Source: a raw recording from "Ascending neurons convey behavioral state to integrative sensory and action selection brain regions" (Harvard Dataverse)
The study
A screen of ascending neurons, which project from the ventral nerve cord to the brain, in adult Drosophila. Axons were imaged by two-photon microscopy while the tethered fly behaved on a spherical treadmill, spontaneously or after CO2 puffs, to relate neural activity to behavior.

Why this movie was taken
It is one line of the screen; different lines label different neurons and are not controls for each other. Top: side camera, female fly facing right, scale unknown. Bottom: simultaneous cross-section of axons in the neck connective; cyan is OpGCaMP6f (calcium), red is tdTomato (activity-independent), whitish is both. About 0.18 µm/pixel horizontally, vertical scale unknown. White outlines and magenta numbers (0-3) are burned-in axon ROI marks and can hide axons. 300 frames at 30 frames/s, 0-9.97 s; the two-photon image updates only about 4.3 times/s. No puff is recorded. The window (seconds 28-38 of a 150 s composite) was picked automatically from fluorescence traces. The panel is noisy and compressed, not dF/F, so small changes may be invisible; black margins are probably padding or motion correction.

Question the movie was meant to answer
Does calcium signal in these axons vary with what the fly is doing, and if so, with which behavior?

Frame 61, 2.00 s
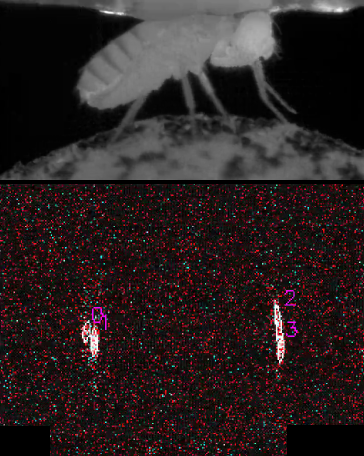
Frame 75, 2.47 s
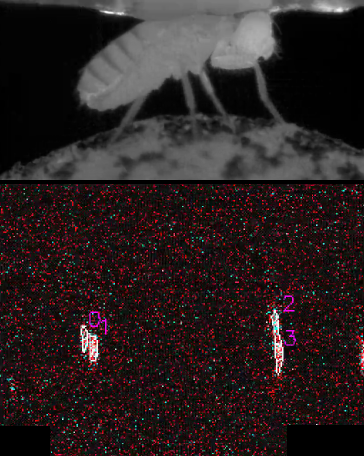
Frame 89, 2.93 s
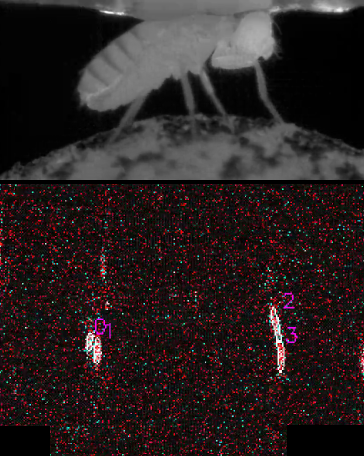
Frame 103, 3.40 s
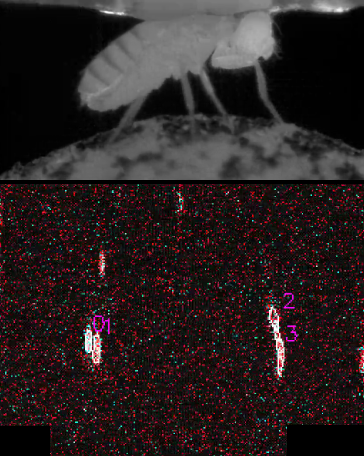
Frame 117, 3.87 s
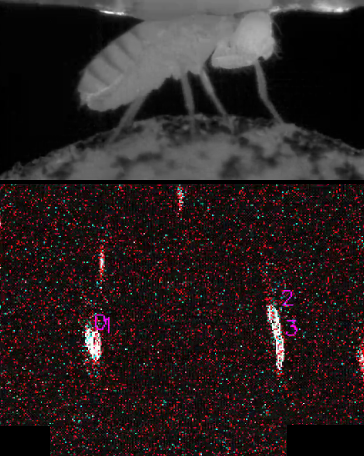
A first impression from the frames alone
A probable left-right axon pair gains calcium when the fly stops and holds it through rest. Seen: tdTomato fills the inside of axon 0 during walking (0.57-0.83 s). From about 3.23 s it is GCaMP-rich and stays so to the end; my notes give ratios of about 0.75 rising to 1.0-1.2. Axon 2 rises less, from about 0.80 to 0.90-1.0, while 1 and especially 3 keep more tdTomato. Established: GCaMP6f signals from brief firing decay within about a second, so a level held for more than six seconds needs continued calcium entry or a changed resting level. Inference: these axons may tell the brain that the fly is at rest, or may be released from suppression during movement. There is only one move-to-rest transition, so slow drift unrelated to behaviour is not excluded.

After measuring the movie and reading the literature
Rest-signalling neck axon brightens when fly stops
At the one moment in this clip when the fly stops moving its legs, one neck axon clearly gains calcium signal and keeps it through about seven seconds of rest, with weaker rises in two axons across the midline, which fits the authors' own naming of this line's neurons as 'rest' neurons.

The decisive test comes first because it cannot be run: this clip has one fly, one stop and no restart of walking, so it cannot by itself prove that these axons encode rest. The window was also picked from fluorescence traces, which favours clips containing a change.

Within that limit the reported change is there. The fly walks, lifts its forelegs together, and stands from about 2.3 s, apart from a brief proboscis extension near 9.3-9.5 s. Axon 0 has a green/red ratio of 0.74 while the legs move and 1.12 at rest; 26 of 26 rest updates exceed the highest of 9 active ones. The calcium channel carries it: green rises from 83 to 140, red barely changes. White outlines do not make it, since removing near-neutral pixels enlarges it to about 2.2-fold. A step near 1.8 s beats a ramp, and survives an added trend. The level lasts about seven seconds, longer than indicator decay (established knowledge), so continued calcium entry or a changed resting level is a fair inference.

The other half of the claim is weaker. Axon 2 rises 18%, but its neighbour axon 3 rises 10%, and both exceed their active maximum in 23 of 26 rest updates. Axon 2 outruns axon 3 by 8% (interval 5-14%). An unnumbered structure at the right edge rises about as much as axon 2, though with only 4 usable active updates (p=0.18), while mid-panel structures do not. Step and ramp tie for axon 2. Axon 1 shows no clear change. So 1 of 4 axons is clear-cut, 2 of 4 change weakly, and the idea that 0 and 2 are left-right counterparts remains an inference: their rest-only correlation, 0.40, equals that of 1 and 2. Four other-line movies show no significant panel-wide relation to motion, but they are not controls.

The source paper supplies what the clip lacks. SS27485 is its 'rest AN' line: traces of specific pairs are predicted by resting, and this is confirmed by averages at rest onset (Fig. 4a,b). The discussion offers limb-tone drive, or tonic activity inhibited by joint movement, as causes; nothing here tests either. I could not view the figures, so whether they plot axons 0 and 2 is unknown. A few descending neurons also encode rest.

The observation is confirmed, strongly for axon 0 and modestly for axon 2. The interpretation agrees with the published result for this line but is only partly supported by the clip itself. A graded difference among the four axons is the only addition, and it is weak.

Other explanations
Slow drift unrelated to behaviour (0.07 for axon 0, about 0.25 for axon 2): adding a linear trend leaves the step in axon 0 (step t=6.2, trend 0.5) and more weakly in axon 2 (2.8, 0.9; step timing was chosen after looking); step and ramp tie for axon 2. One transition cannot exclude drift; the paper's many-epoch averages do so for the line, not for this clip.
Movement or focus artefact (0.05 for axon 0, 0.2 for axons 2 and 3): axons shift during walking, and rises in axon 3 and the right-edge structure fit a shared contribution; axon 0 red is stable and adjacent axon 1 hardly changes.
Outline, saturation or segmentation artefact (0.03): effect survives removal of near-neutral pixels and boundary shifts. Clipping can still compress sizes.
Shared rest signal in axon 3 as well (0.4, not exclusive with the main explanation): real weak activity or optical spill from axon 2.
Mechanism, open: drive from limb-tone circuits or tonic firing inhibited by joint movement; both are the authors' proposals and neither is tested here.

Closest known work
PMC10076225 (opened): nearest; same driver line and dataset, same finding (rest-encoding pairs) and both mechanistic ideas; differs in using whole trials, dF/F and regression rather than one 10 s clip. Nothing of substance is left as new. PMC9605690 (passages opened): a very small fraction of descending neurons encode resting; similar signal, other cell class. PMC10168698 (abstract only): serotonergic brain neurons inhibited during walking; different cells. PMC12222017 (opened and searched within): no SS27485 match.

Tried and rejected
Cannot be run: restart of walking, repeat stops, cell tracing, raw dF/F. Rejected as main cause of the axon 0 change: outlines, ROI boundary, threshold, linear drift alone. Withdrawn from my first version: a slow creep of axon 0 during rest (rho 0.41, p=0.04), since a trend added to the step is not significant (t=0.5). Axon 2 step versus ramp is undecided. The 5.3 s frame-difference spike has no visible leg movement and is probably a compression refresh. No proboscis-specific response can be separated with 4 updates after 9.2 s. Could processing have made it? Registration, display clipping and compression could shape the small changes in axons 2 and 3. The excerpt was chosen from fluorescence traces, which favours windows with a change and makes the coincidence with stopping less informative. Searches found no other report of these neurons.

